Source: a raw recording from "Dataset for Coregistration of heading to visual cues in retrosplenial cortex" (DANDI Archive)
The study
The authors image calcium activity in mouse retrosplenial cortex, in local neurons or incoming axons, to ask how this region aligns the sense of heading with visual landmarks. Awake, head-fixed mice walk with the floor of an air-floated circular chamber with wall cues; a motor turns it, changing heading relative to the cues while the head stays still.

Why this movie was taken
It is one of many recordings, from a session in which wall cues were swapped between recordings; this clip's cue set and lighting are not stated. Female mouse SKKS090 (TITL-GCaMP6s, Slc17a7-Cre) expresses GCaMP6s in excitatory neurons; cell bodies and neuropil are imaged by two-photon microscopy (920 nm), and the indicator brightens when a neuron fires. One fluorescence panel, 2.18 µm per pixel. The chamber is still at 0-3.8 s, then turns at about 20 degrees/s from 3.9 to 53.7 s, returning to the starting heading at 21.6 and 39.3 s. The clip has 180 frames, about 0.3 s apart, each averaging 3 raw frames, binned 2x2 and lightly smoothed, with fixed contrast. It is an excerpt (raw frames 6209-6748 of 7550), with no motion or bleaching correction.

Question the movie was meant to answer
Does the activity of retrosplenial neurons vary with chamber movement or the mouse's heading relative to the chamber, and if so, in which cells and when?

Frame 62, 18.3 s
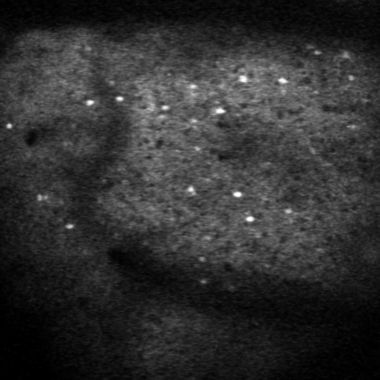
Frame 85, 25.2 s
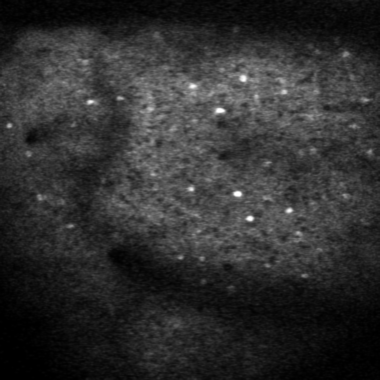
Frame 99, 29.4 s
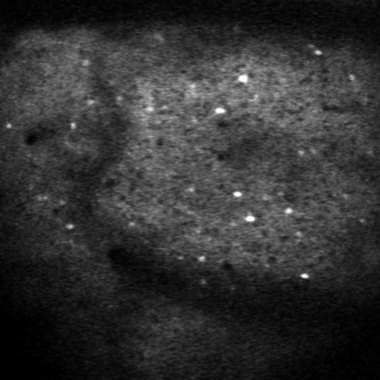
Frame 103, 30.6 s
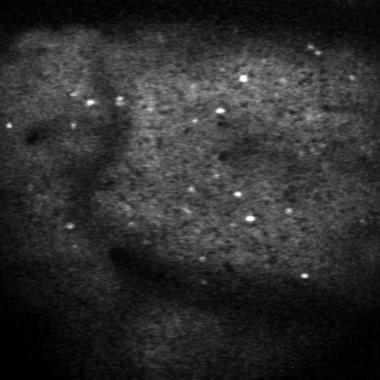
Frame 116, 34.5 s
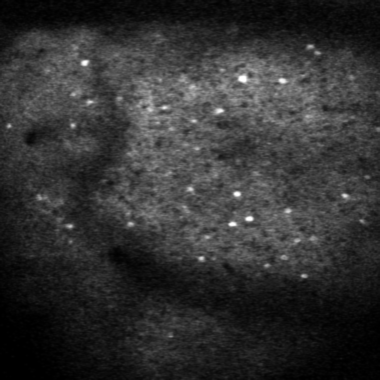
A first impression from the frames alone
The weaker late upper neuron comes on in all three laps, with its last two onsets about one turn apart. Seen in the sheets: this soma is clear at 18.3-22.8 s, faint by about 25-28 s, clear again from 32.1 to 39.9 s, faint at 41.4 s, absent around 43-49 s, and visible again at 50.4 s. The second and third appearances, near 32 and 50 s, both fall at roughly 210-225 degrees, close to one 17.7 s turn apart. Note 10 calls the predicted 35-36 s return uninformative because the cell was already bright, but a broadly tuned cell would be on by then. Against tuning, the first-lap onset is later in heading (about 270 degrees) and the third response wanes by 51.3 s. It may be the best single-cell heading candidate in the clip, or a cell with a slow rhythm of about 16-18 s that happens to match the turn.

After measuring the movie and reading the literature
One flickering neuron: heading link not established
A mouse retrosplenial neuron that seemed to switch on once per turn of the surrounding chamber actually fired in 11 irregular bursts, and under three turns of data cannot tell whether the repeats follow heading or chance.

The test that would settle this, the same cell over many more turns or with the chamber still, cannot be run: the excerpt holds 2.8 turns, one short still period, and no matching field in the other movies.

The first reader picked out a small bright cell body and suggested that it comes on in each turn, with its last two onsets one turn apart. The cell is real, far above tissue noise, and not an effect of clipping or image drift. Rises at 31.5 and 49.2 s fall at 205 and 206 degrees of rotation.

The still frames missed most of its activity. It gives 11 rises, 5 of them large, with intervals of 1.5-7.8 s, including rises where it looked faint or absent. With that many events some must coincide: random rotation of each lap's events gives a lap 2-lap 3 match within 3 degrees in 19% of draws, and a three-lap match as tight as 214/205/206 in 9%. Onset activity correlates across one turn at r=0.14-0.21, p=0.19-0.36, and 42 of 113 cells in the movie score higher.

Several measurements lean the other way. Laps 1 and 2 resemble each other (r=0.63 and 0.49, p at most 0.02), rises in laps 2 and 3 weakly (r=0.39, p=0.06), and a cruder repeat measure gave p=0.04; laps 1 and 3 do not match at all. The test also has limited power. It detects simulated reliable tuning in 67-78% of runs but loose tuning in only 15-25%. So reliable one-heading tuning is unlikely, while loose or several-peaked tuning stays open.

A 16-18 s rhythm is poorly supported: no correlation at that lag over the moving period, and p=0.10 when counted from 18 s. Chamber-locked focus change is unlikely for the sharp onsets, since quiet texture shows no one-turn repeat, but slow axial drift could scale brightness. Averaging three raw frames makes one frame 6 degrees, so the 205/206 match is no finer than that; the short excerpt is what makes chance matches likely.

The source paper already shows heading-selective neurons in this preparation, 452 of 3179, with a turn-by-turn shuffle test. If this cell is tuned, it is one of those. Seen: one neuron, 11 bursts, one pair a turn apart. Untested: cause and mechanism. The claim covers this one cell only.

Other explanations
(a) Real but loose heading or cue tuning, perhaps several-peaked: about 35%. FOR: recurrences at 97/87/114 and 214/205/206 deg; lap 1-2 similarity; 14.2% of cells in the source are heading selective; target r=0.17 equals the median for simulated loose three-peak tuning, and only 10% of untuned simulations exceed 0.21. AGAINST: chance levels above; laps 1 and 3 unalike; lap-1 events near 97 and 214 deg are small.
(b) A 16-18 s internal rhythm: about 3%. AGAINST: burst intervals 1.5-7.8 s; whole moving-period fluorescence at 17.7 s lag r=0.02. FOR: from 18 s onward r=0.38, but p=0.10 against an autoregressive null.
(c) Chamber-locked motion or focus: about 4%. Trace changes correlate -0.19 and 0.09 with shift changes and 0.01 with sharpness; quiet tissue texture has no similarity bump at 360 deg. AGAINST dismissal: slow texture components correlate with the cell's level (up to |r|=0.56) and up to 52% of their variance fits rotation plus trend, so slow axial drift could scale its level; sharp onsets are not explained.
(d) Shared arousal or walking bursts: about 3%. Target rises vs mean of other cells r=-0.06. The 18.0 s onset is shared with the neighbour, but later fast changes are not (r=-0.04). Behaviour not available.

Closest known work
PMC10082791 (opened), nearest: same preparation and same kind of claim, heading-selective retrosplenial neurons, shown over repeated turns with a shuffle test; differs in that this cell does not pass a similar shift test in 2.8 turns. Nothing is left as new if it is tuned. PMC9761682 (opened): rat retrosplenial neurons with two- or fourfold tuning in symmetric environments; our walls are four different cues and the several-peak pattern is not significant. PMC10781645 (opened): minute-scale sequences in entorhinal cortex, not seen in visual cortex or parasubiculum; this cell is not shown to be periodic. PMC5557927, PMC7064342: abstracts in search results only.

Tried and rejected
Best single-cell candidate: rejected; target ranks 12th of 113 on the crude measure and 43rd on the finer one, while cells at (274,258) and (76,233) reach r=0.73 and 0.57, so the measure does find repeating cells. Population one-turn recurrence: mean r 0.070 vs null 0.007, but similar at 240 and 450 deg; 17 of 113 cells pass against 5.7 expected, which is compatible with tuned cells elsewhere but does not include the target and may share population events. Per-lap preferred heading (302, 287, 170 deg) is weak evidence: vectors in laps 2-3 are only 0.13-0.23 and lap 3 is partial. Neighbour correlations in checks used the wrong source and were redone in a check. A check failed on a script error; rerun as a check.

